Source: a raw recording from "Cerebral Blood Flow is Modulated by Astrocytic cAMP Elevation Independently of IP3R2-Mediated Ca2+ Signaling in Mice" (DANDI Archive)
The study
The authors ask whether raising cAMP in astrocytes, cells that wrap brain vessels, changes vessel diameter, and whether this needs calcium release through IP3R2. In test mice, astrocytes carry bPAC, an enzyme that makes cAMP under blue light.

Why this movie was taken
It is one of many recordings, from the control group for the bPAC mice; what the controls expressed, if anything, is not stated. A male C57BL/6J mouse, 10 weeks old, under ketamine-xylazine, was filmed from above over somatosensory cortex with a one-photon macroscope. Albumin-mScarlet labels plasma; astrocytes and cAMP are not shown. Left: fluorescence. Right: smoothed change from the first 18 s, black -5%, grey none, white +5%. Bright lines along both walls mean widening, dark lines narrowing; one of each means movement. Even brightening of all vessels can come from background bleaching. A 25 ms blue pulse is expected at about 19 s, but its time is not stored or clearly visible here. The clip covers 0 to 119.2 s of an excerpt, 0.8 s per frame (four raw frames averaged). Sideways shifts and broad brightness changes were corrected. Scale not recorded; the view may be rotated or mirrored.

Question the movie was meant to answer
In a control mouse, do surface vessels change in width or brightness around the light pulse, and if so, which ones and when?

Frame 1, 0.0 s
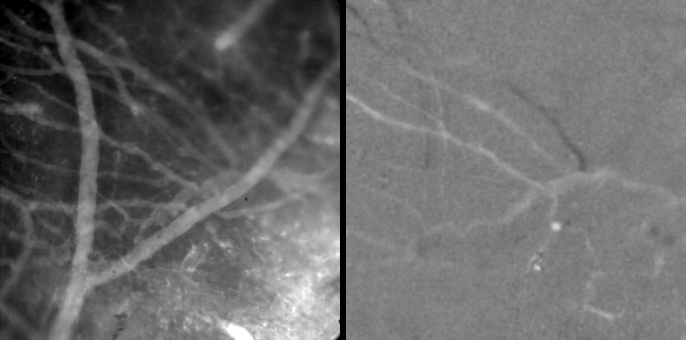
The surface vessels of somatosensory cortex are being filmed in an anaesthetised control mouse, with albumin-mScarlet filling the plasma so that each lumen shines. Two broad trunks that merge into one are probably veins draining the cortex. Thinner branches run between and across them, and some are probably arterioles, whose smooth muscle sets tone and so local flow. Astrocyte endfeet, unseen here, wrap vessels inside the cortex. The study asks whether cAMP made in astrocytes by bPAC changes vessel diameter, and this control helps show what vessels do without that test manipulation, including spontaneous vasomotion and any effect of the light itself.

The vessels are not at a perfectly steady baseline, even though the pulse is expected only at about 19 s. One connected, branching tree already carries more plasma signal than its own 18 s average, while a neighbouring branch that meets it carries less, and the broad trunks barely differ from theirs. A change confined to one tree argues against uniform bleaching. Each vessel is brighter or dimmer as one line along its core, without paired lines at the walls, so a changing share of plasma and red cells is a better guess than a change in width, though one frame cannot settle it. Small bright spots lie along a small vessel beyond the oblique trunk and may be plasma-rich blood there.

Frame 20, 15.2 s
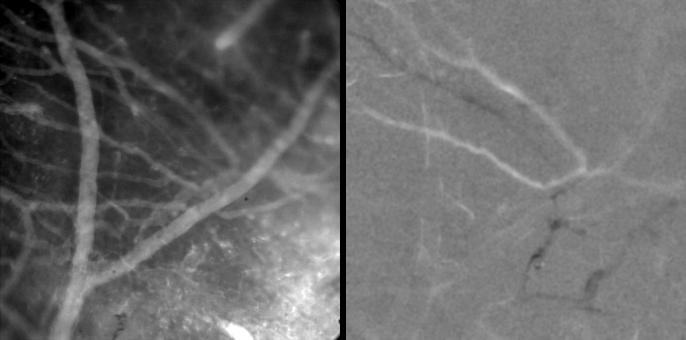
Before the expected pulse, the thin branches are fluctuating individually rather than drifting together in width. In the branch that was dimmer at the start, which forks into two limbs at one end, the sign reverses every second or two: plasma fills its unforked tip and body at 5.6 s and its limbs at 6.4 s, red-cell-rich blood darkens the tip at 7.2 s and the whole branch at 8.0 s, and at 8.8 s only the body and limbs are still dark while plasma has returned to the tip. A lower branch follows a different course: dim at 2.4 s, bright up to the junction at 6.4 s and beyond it at 7.2 s, dim at 8.8 s, bright at 10.4 s and again now, while small branches beyond their junction are now dim. The two broad trunks barely change.

Each branch changes as a single line, without resolved paired walls, and its two ends often differ in sign. Slow arteriolar tone would not do this. Passing plasma-rich and red-cell-rich stretches of blood are more likely, since red cells exclude albumin. The fronts suggest flow from tip to limbs in the forked branch and from the field edge to the junction in the lower one. Any later response must exceed this spontaneous variation.

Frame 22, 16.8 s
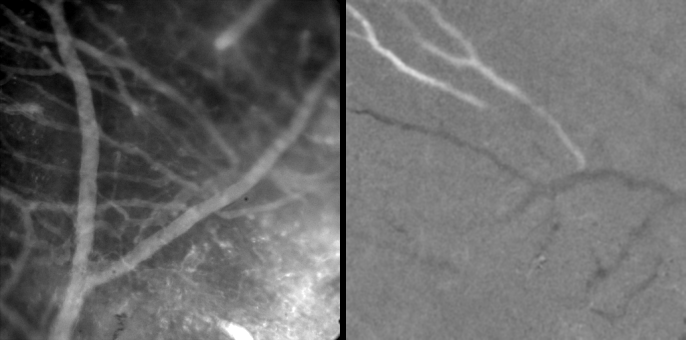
Before the expected pulse, blood of differing plasma content appears to be moving through the thin branches. One branch is dim at 15.2 s; at 16.0 s a plasma-bright stretch fills only its portion nearest the edge of the field, and by 16.8 s it has extended much farther along the branch. Such an advancing front suggests flow inward from that edge, though I am inferring this from one passage.

The lower branch, bright at 15.2 s, is near neutral at 16.0 s and dim along its length at 16.8 s, most strongly toward the field edge and least near the junction, which also fits inward flow. The vessel beyond the junction turns dim one sample sooner, together with a small vessel alongside the oblique trunk that meets it, so it probably collects blood from several tributaries. The forked branch stays plasma-bright right up to its tip beside that junction, so its contents are separate.

A faint bright line along one wall of a trunk, without a dark partner, is gone by 16.8 s; it is possibly a plasma-rich streamline. The trunks show no paired wall change.

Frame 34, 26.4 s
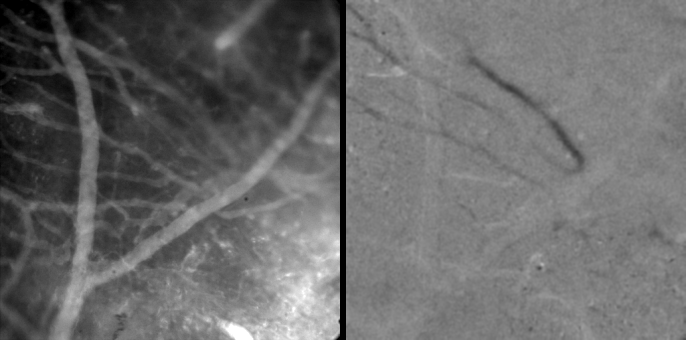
Around and after the expected pulse at about 19 s, the thin branches continue the blood-content fluctuations seen earlier, with no shared widening or narrowing. The branch with two limbs has been mostly plasma-bright since 13.6 s, is brightest at 18.4 s and is nearly neutral by 20.0 s, while the lower branch is at its darkest at 19.2 to 20.0 s and largely recovers by 21.6 s. These opposite signs, and similar swings before the pulse, argue against a light response, though they do not exclude a small one.

The middle branch alternates between bright and neutral or dim, and at 18.4 s only its far part remains bright, consistent with a plasma-rich stretch moving inward. The two-limbed branch runs the other way: its tip begins to dim at 24.8 s, is plainly dark at 25.6 s, and the darkness reaches back to the fork at 26.4 s, while the limbs stay faintly bright. Red-cell-rich blood entering at the tip and advancing toward the fork would do this, as in an arteriole dividing in two. The trunks brighten only faintly, without clear paired walls.

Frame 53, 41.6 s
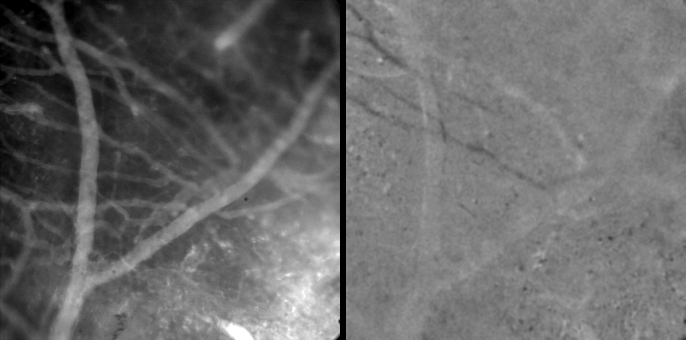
After the expected pulse, blood of changing plasma content still passes through the thin branches, with no shared lasting change in width. In the two-feeder branch the traffic runs from its tip to the fork, so its supposed feeders are the limbs it feeds. Plasma in the tip half at 30.4 s is in the near half and limbs at 31.2 s; a dark body follows at 32.8 s, and the next plasma fills the tip half at 33.6 s and the limbs at 34.4 s. After strong brightening at 36.0 to 36.8 s, red-cell-rich blood takes the tip at 38.4 s, the body at 39.2 s and only the fork and limbs at 40.0 s, when the tip is bright again.

At 28.8 s this branch is dark while the lower branch is bright through the junction and beyond. Such separate contents suggest separate streams. The lower and middle branches carry blood inward and may be venules converging there, whereas this branch, dividing as it carries blood away, is more likely an arteriole beside them.

One trunk shows a bright line along one wall and a dark line along the other at 33.6 and 41.6 s, suggesting slight movement or separate streams rather than widening.

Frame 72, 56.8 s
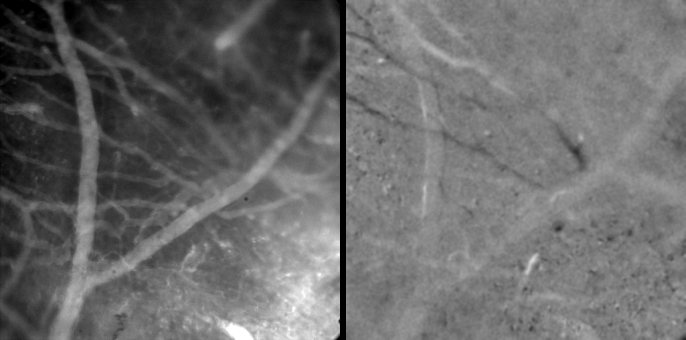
Blood of alternating plasma content still moves through the thin branches, with no sign of a delayed, shared widening about 25 to 38 s after the expected pulse. In the two-feeder branch, the limbs are plasma-bright and the far half dim at 44.0 s; new plasma enters at the tip at 45.6 s, fills the whole length at 46.4 s and is left in the limbs at 47.2 s. Red-cell-rich blood then takes the tip at 47.2 s, most of the body at 48.8 s and only the limbs at 49.6 s, behind which the tip is faintly bright. The branch is strongly bright at 52.0 and 54.4 s. At 56.8 s the limbs are still bright while the tip is dark, as expected when the next red-cell-rich stretch enters at the tip.

The middle branch carries short bright and dark segments together at 46.4 s, easier to explain by separate parcels of blood than by uniform tone. The lower branch is bright through the junction at 44.0 s while the middle branch is dim, so the streams meeting there differ in content.

One trunk's bright wall line, with a dark line opposite, persists and strengthens by 52.0 s, favouring a slight lateral shift over widening, though a streamline remains possible.

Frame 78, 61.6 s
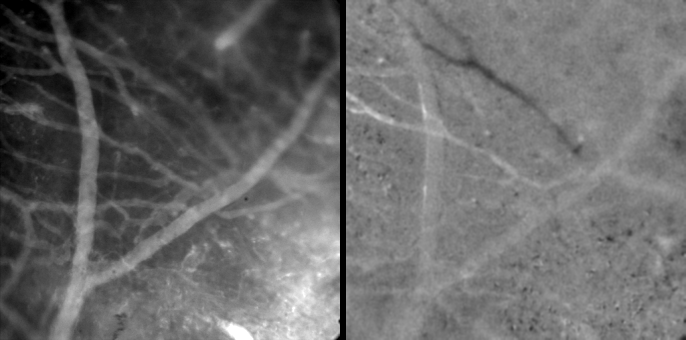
Blood of changing plasma content still passes through the thin vessels about 38 to 43 s after the expected pulse, with no common widening. The clearest case is a small vessel on the far side of the oblique trunk. It is plasma-bright away from the trunk at 57.6 s, the brightness reaches toward the trunk at 58.4 s, and only the part nearest the trunk stays bright at 59.2 s, as a plasma-rich parcel moving that way would do.

The lower branch turns from dark to faintly bright, reaching the junction by 60.0 s and strengthening by 61.6 s, while the two-feeder branch darkens. That darkening starts at its tip at 59.2 s, covers the far half at 60.0 s and most of the body at 60.8 s, and reaches the limbs by 61.6 s. One red-cell-rich stretch moving from tip to fork explains this within consecutive samples, without local narrowing.

The trunk's one-sided bright wall line persists, still without the paired lines of widening.

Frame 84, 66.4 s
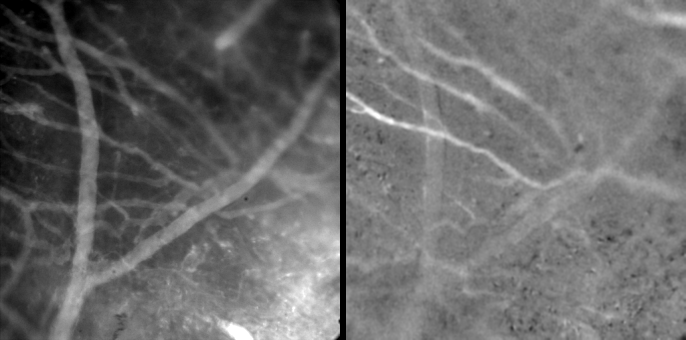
The branches are exchanging blood of different plasma content, and only at the end do several become plasma-rich together. In the lower branch, brightness is strongest near the edge of the field at 61.6 s, fills the branch by 62.4 s and extends past the junction at 63.2 s. In the middle branch, a bright stretch shifts from its near to its far part over 62.4 to 63.2 s, with dark blood behind, so both probably flow inward.

The two-feeder branch runs opposite: at 62.4 s plasma brightens its far half while the limbs are still dark, and the limbs brighten at 63.2 s; the same order recurs at 65.6 to 66.4 s. This fits an arteriole carrying blood from its tip and splitting in two.

All three are nearly neutral at 64.0 to 64.8 s, then bright at 66.4 s. Staggered fronts, already visible at 65.6 s, favour shared timing of plasma delivery, or coincidence, over common dilation, and so late a change is not clearly tied to the pulse. The trunks still lack paired bright walls.

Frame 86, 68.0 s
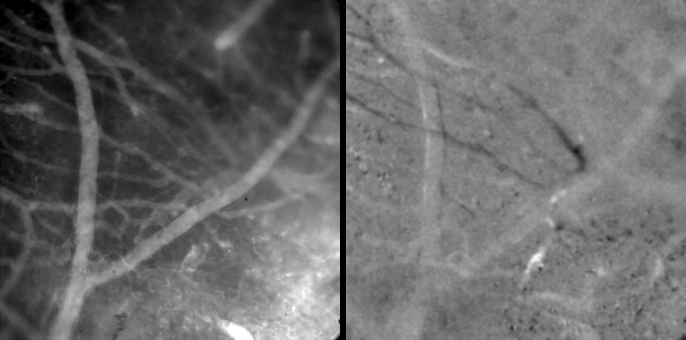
The thin branches lose their shared plasma-rich state within 1.6 s, because parcels of red-cell-rich blood probably replace it. In the lower branch, the part nearest the edge of the field fades first: by 67.2 s the brightness is strongest past the junction, and by 68.0 s the branch is dark up to the junction while the vessel beyond is near neutral. The middle branch also keeps a faint bright far part at 67.2 s, then darkens near the edge. Both sequences support inward flow.

The two-feeder branch empties the other way. Its plasma, in the body at 66.4 s, is mainly in the limbs at 67.2 s, and by 68.0 s only a faint limb remains bright while red-cell-rich blood has entered at the tip and darkened the far half. That again fits flow from tip to fork.

A small vessel beyond the oblique trunk brightens at 67.2 s and more strongly at 68.0 s, with bright spots toward the trunk, perhaps another plasma parcel. Such a rapid, uneven reversal argues against sustained dilation at 66.4 s. One trunk still has opposite-signed walls, favouring slight movement over widening.

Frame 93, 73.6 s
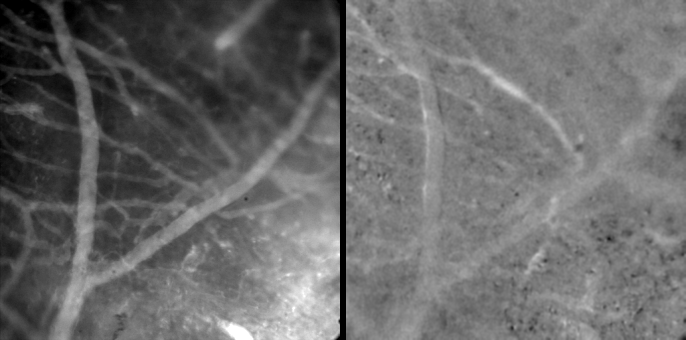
The two-feeder branch looks like an arteriole splitting in two, with alternating blood contents passing from its tip toward the supposed feeders. Red-cell-rich blood darkens its far half at 68.0 s and is darkest near the fork at 68.8 s. Plasma brightens the far half at 69.6 s and a forked limb at 70.4 s, while the tip darkens again. That darkness spans most of the branch at 72.0 s and remains only near the fork at 72.8 s, before plasma fills the length at 73.6 s. Parcels missed between samples could mimic one such sequence, but hardly several of uneven spacing.

By contrast, the branch dark to its junction at 68.0 s is plasma-bright at its far part by 70.4 s, with dark blood behind, as converging inward flow predicts. Beyond the oblique trunk, brightness in the small vessel shifts toward the trunk by 69.6 s, probably another plasma parcel.

About 50 to 55 s after the expected pulse, these swings still show no shared dilation; the trunk's opposite-signed walls persist.

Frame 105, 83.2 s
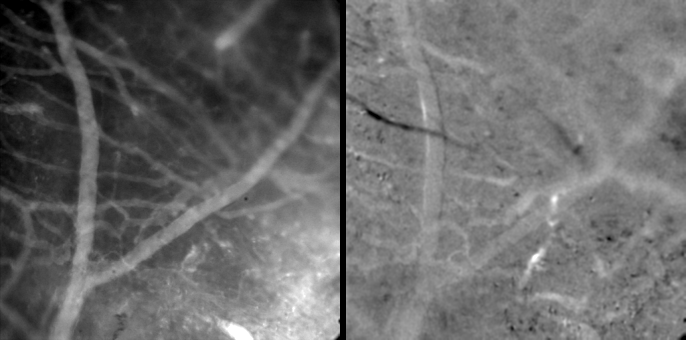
Blood of differing plasma content keeps passing through the thin branches about 55 to 64 s after the expected pulse, without sustained, shared widening. Several become plasma-rich together at 78.4 s, as at 66.4 s, but by 80.0 s most have faded and the lower branch is red-cell-rich and dark.

Partial fills again support inward flow. At 81.6 s, brightness in the middle branch runs from the field edge across the trunk and stops just beyond it; at 83.2 s, a strong dark stretch in the lower branch does the same. Both continue across the trunk, so they probably cross it rather than drain there.

The two-feeder branch is bright mainly in its far part at 76.8 s, then most strongly near its fork at 78.4 s. At 83.2 s its tip is dark while plasma remains near the fork. Both fit tip-to-fork flow, although the samples could miss parcels.

The small vessel beyond the oblique trunk brightens, fades by 78.4 s and brightens again, probably as repeated plasma-rich parcels pass. The other trunk's opposite-signed walls persist, arguing against dilation.

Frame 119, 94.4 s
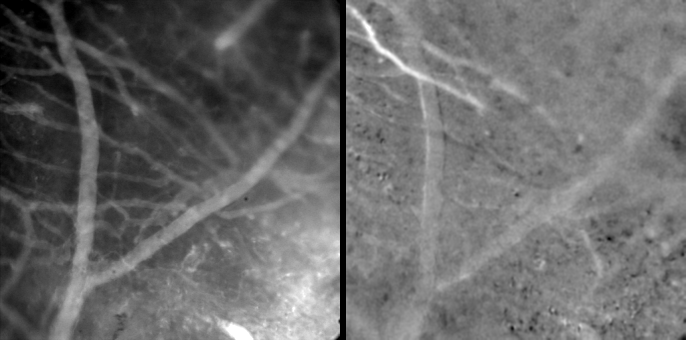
The two-feeder branch gives stronger support for an arteriole carrying blood from its tip to the fork, with a new parcel about every second or two. Plasma behind the dark tip of 83.2 s enters at 84.0 s and is in the limbs at 84.8 s. The next red-cell-rich stretch holds the tip at 84.8 to 85.6 s, darkens the body at 86.4 s and reaches the limbs at 87.2 s, with plasma-rich blood behind it. The tip is dark again by 88.0 s, that darkness crosses the body at 89.6 s, and plasma fills the far half at 90.4 s and the limbs at 91.2 s. Another plasma parcel enters by 92.0 s and fills the branch to its limbs at 92.8 s, before the tip fades.

In the lower branch, plasma appears faintly at the field edge at 84.8 s behind dark blood, again favouring inward flow. Later red-cell-rich blood darkens it toward the oblique trunk by 89.6 s, largely clears at 91.2 s, and a darker stretch follows at 92.8 s and fades. The middle branch becomes strongly plasma-rich by 94.4 s, from the edge to just past the trunk, about where it stopped at 81.6 s. That earlier stretch had moved on by 82.4 s, so this is probably another front.

About 64 to 75 s after the expected pulse, these opposite, brief changes do not resemble shared dilation. The trunk's opposite-signed walls persist.

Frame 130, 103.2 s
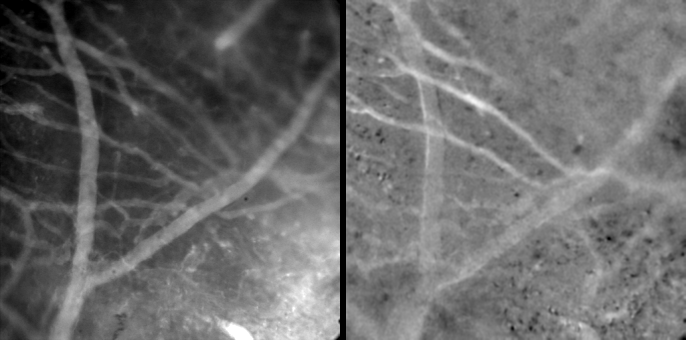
Blood of alternating plasma content still passes through the thin branches about 75 to 84 s after the expected pulse, without shared, lasting widening. In the middle branch, plasma that stopped just past the trunk at 94.4 s fills the far part, the junction and the vessel beyond at 95.2 s, and has left by 96.0 s. A second stretch does the same from 98.4 to 99.2 s. Each stopping point was therefore a moving front, not the vessel leaving focus, and plasma crosses from field edge to junction in about 1 s.

In the lower branch, red-cell-rich blood deepens until it darkens the whole length and reaches past the junction at 97.6 s. It clears by 99.2 s, and by 103.2 s plasma fills the branch almost to the junction, again favouring inward flow.

The two-feeder branch brightens at its tip at 97.6 s and in its body and limbs at 98.4 s, then sends further parcels from tip to limbs at 99.2 to 100.0 s and 101.6 to 103.2 s. This fits tip-to-fork flow. Small vessels beyond the oblique trunk brighten at 97.6 and 101.6 s too, so a shared rhythm, perhaps breathing sampled too slowly, is possible.

The trunk's opposite-signed walls persist.

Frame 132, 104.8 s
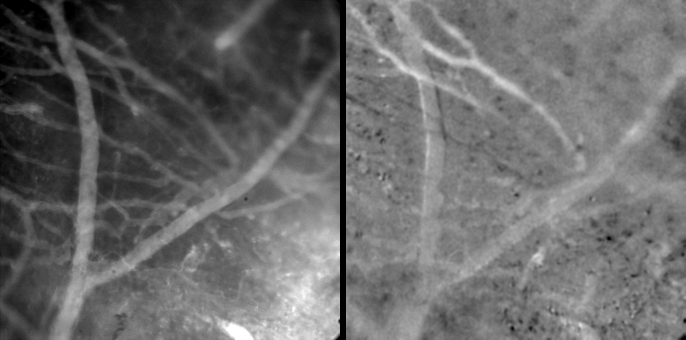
The thin branches pass plasma-rich and red-cell-rich blood along within single 0.8 s steps, about 84 to 86 s after the expected pulse. In the two-feeder branch, the limbs are plasma-bright at 103.2 s. By 104.0 s they are near neutral while brightness fills the hooked tip and far half, ending partway along. At 104.8 s plasma reaches both limbs as the tip fades, which again favours an arteriole carrying blood from tip to fork.

The middle branch clears to a faint far remnant by 104.0 s, then refills from the field edge to just past the trunk, supporting inward flow. The two-feeder branch's hook curves to meet the middle branch's far end at 104.0 s, and plasma was there one sample before, so some of it could turn into the hook. However, the tip has often filled with plasma when that far end was neutral, as at 65.6 and 87.2 s, so overlapping vessels with separate supplies are more likely.

The lower branch goes from bright to slightly dark, so the branches share no lasting dilation. The trunk's dark wall is clearer opposite its bright one, favouring slight movement over widening.

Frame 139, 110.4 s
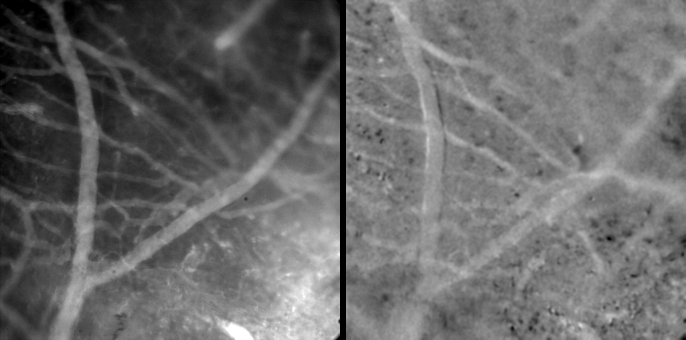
The middle branch sends plasma on to the vessel beyond the junction, while the two-feeder branch carries its own parcels away from the hook. The plasma stretch that had just crossed the trunk at 104.8 s fills the middle branch around the hook by 105.6 s. The two-feeder branch then brightens most in its body at 106.4 s and in its limbs at 107.2 s, again tip to fork. This timing alone would allow plasma to turn back through the hook. However, the tip was already filled at 104.0 s while the middle branch's far end was fading, and it fills again at 108.8 s with that far end near neutral, so the middle branch is not clearly its source.

As the middle branch fades from its edge, its far part and the vessel beyond are bright together at 107.2 s, and again at 110.4 s. A red-cell-rich stretch darkens the lower branch through the junction at 108.8 s. By 110.4 s plasma has crossed the trunk but stops short of the junction, so the two streams probably converge there.

Some 86 to 91 s after the expected pulse, these are passing parcels, not shared dilation. The trunk's opposite-signed walls persist.

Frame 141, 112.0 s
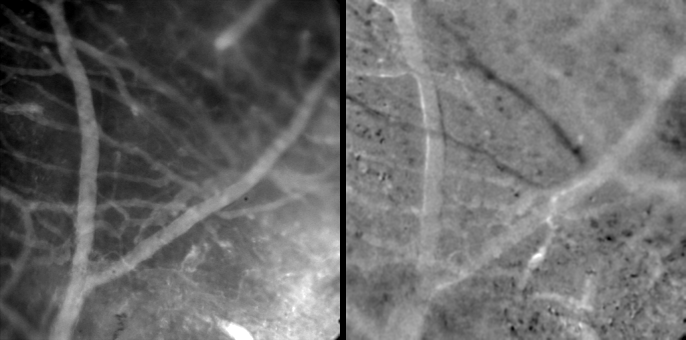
Red-cell-rich blood fills the two-feeder branch from its tip, the clearest sequence yet for an arteriole carrying blood toward its fork. The tip alone is dark at 110.4 s, the far half by 111.2 s and nearly the whole length by 112.0 s. The middle branch's adjacent end was plasma-bright at 110.4 s, then faded to neutral, so it is not an obvious source of this dark blood; overlap at the hook, with another supply to the branch, is more likely.

The middle branch, after its plasma has moved on to the vessel beyond, stays near neutral with no new plasma front, while the lower branch loses plasma and darkens through to its junction. Beyond the oblique trunk, a bright parcel in the small vessel extends toward the trunk, where a bright streak may be its plasma draining in.

These opposing changes some 93 s after the expected pulse are not shared dilation or narrowing, and the trunk's opposite-signed walls persist.

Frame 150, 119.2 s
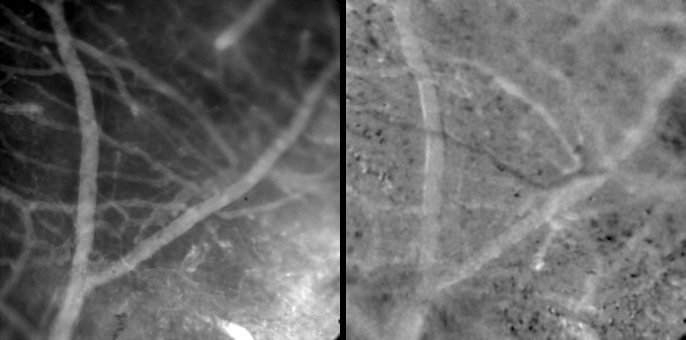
Plasma-rich and red-cell-rich blood keeps streaming through the thin branches, and consecutive samples again support the inferred directions. In the middle branch, plasma runs from the field edge to just past the trunk at 113.6 s; at 114.4 s only the far part and the vessel beyond the junction are bright, and by 115.2 s mainly that vessel is. In the two-feeder branch, plasma passes from the body to the limbs while the tip darkens by 115.2 s. That dark tip follows plasma at the middle branch's far end, so the two vessels again seem to have separate supplies.

Similar patterns at 113.6 and 116.8 s suggest a shared rhythm, possibly aliased breathing. The lower branch is dark through its junction at 119.2 s while the nearby hook is plasma-bright.

To the end, about 100 s after the expected pulse, I see spontaneous changes in blood content in the thin branches, but no clear light-locked or sustained width change: averaged over several seconds, the trunks and the three main thin branches stay within about 2% of their starting width. The faintly brighter trunks still lack paired bright walls, and one keeps its opposite-signed walls, both shifted the same way. Smaller or briefer diameter changes remain possible.

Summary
Surface vessels carry blood into and out of somatosensory cortex; albumin-mScarlet marks plasma, while red cells exclude it. From the start, the thin branches changed individually, often reversing within a second or two. By 16.0 to 16.8 s, a bright front extended along one branch, showing passing stretches of plasma-rich and red-cell-rich blood rather than slow changes in tone. These swings continued to 119.2 s. Several branches brightened together at 66.4 and 78.4 s, but the state broke up within about 2 s.

The lower and middle branches carry blood inward to a shared junction, as venules would (7.2, 95.2, 113.6 to 115.2 s); plasma crosses the middle branch in about 1 s. The two-feeder branch runs the other way, from tip to fork, and is probably an arteriole dividing in two (7.2 to 8.8, 38.4 to 40.0, 110.4 to 112.0 s); its limbs follow its tip by about 1 s. These delays are similar for slow and fast fluctuations, so the 0.8 s sampling is unlikely to have reversed them. The broad trunks, probably veins, brightened faintly; one gradually gained opposite-signed walls, clear by 33.6 s, as both its edges shifted slightly the same way. That is movement, not widening.

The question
The movie answers this largely in the negative. Brightness changes in the thin branches, but similarly before the expected pulse (0.0, 7.2, 16.8 s) and long after it (68.0, 103.2, 119.2 s). Around 18.4 to 26.4 s, branches changed with opposite signs and no shared response appeared. No vessel showed sustained bright lines along both walls. The thin branches brightened along their cores and were no wider when bright than when dark, and averaged over several seconds the trunks and three main thin branches stayed within about 2% of their starting width, so I identify none that widened. The trunks' slow, faint brightening (about 1% by 103.2 to 119.2 s) could reflect background bleaching. A smaller or briefer response remains possible, because content changes limit width measurement and the pulse time is unverified. One control cannot establish what bPAC does.

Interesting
First, plasma content fluctuates in thin branches while the trunks stay steady. Uneven sharing of red cells at upstream forks, or plasma skimming, known from other work (PMC4065105), could cause this, with trunks averaging many streams. I am fairly confident that content, not width, changes here, but less so of the cause. Labelling red cells and plasma together, with fast line scans, would separate content, speed and width.

Second, neighbouring branches with different contents meet beside the oblique trunk (28.8, 119.2 s), and the hook at the two-feeder branch's tip lies close to them. Plasma in the middle branch's far end does not reliably appear next in the hook, so converging venules beside an overlapping arteriole are the likelier explanation; the arteriole's own supply is not seen. Depth-resolved two-photon imaging with an arterial-wall dye would show identity and connections.

Third, the swings share a loose rhythm of about 4 s across several branches, and distant vessels sometimes brighten together (97.6, 101.6 s). Two other control recordings, one from this mouse, fluctuate at a similar rate. Under ketamine-xylazine, mice in other work breathed at about 3 to 4 per second with heartbeats at 3 to 5 per second (PMC8222234), so either could appear as a slow rhythm at this sampling; confidence in that cause is low. Analysing the unaveraged frames against recorded breathing and heartbeat would test it.

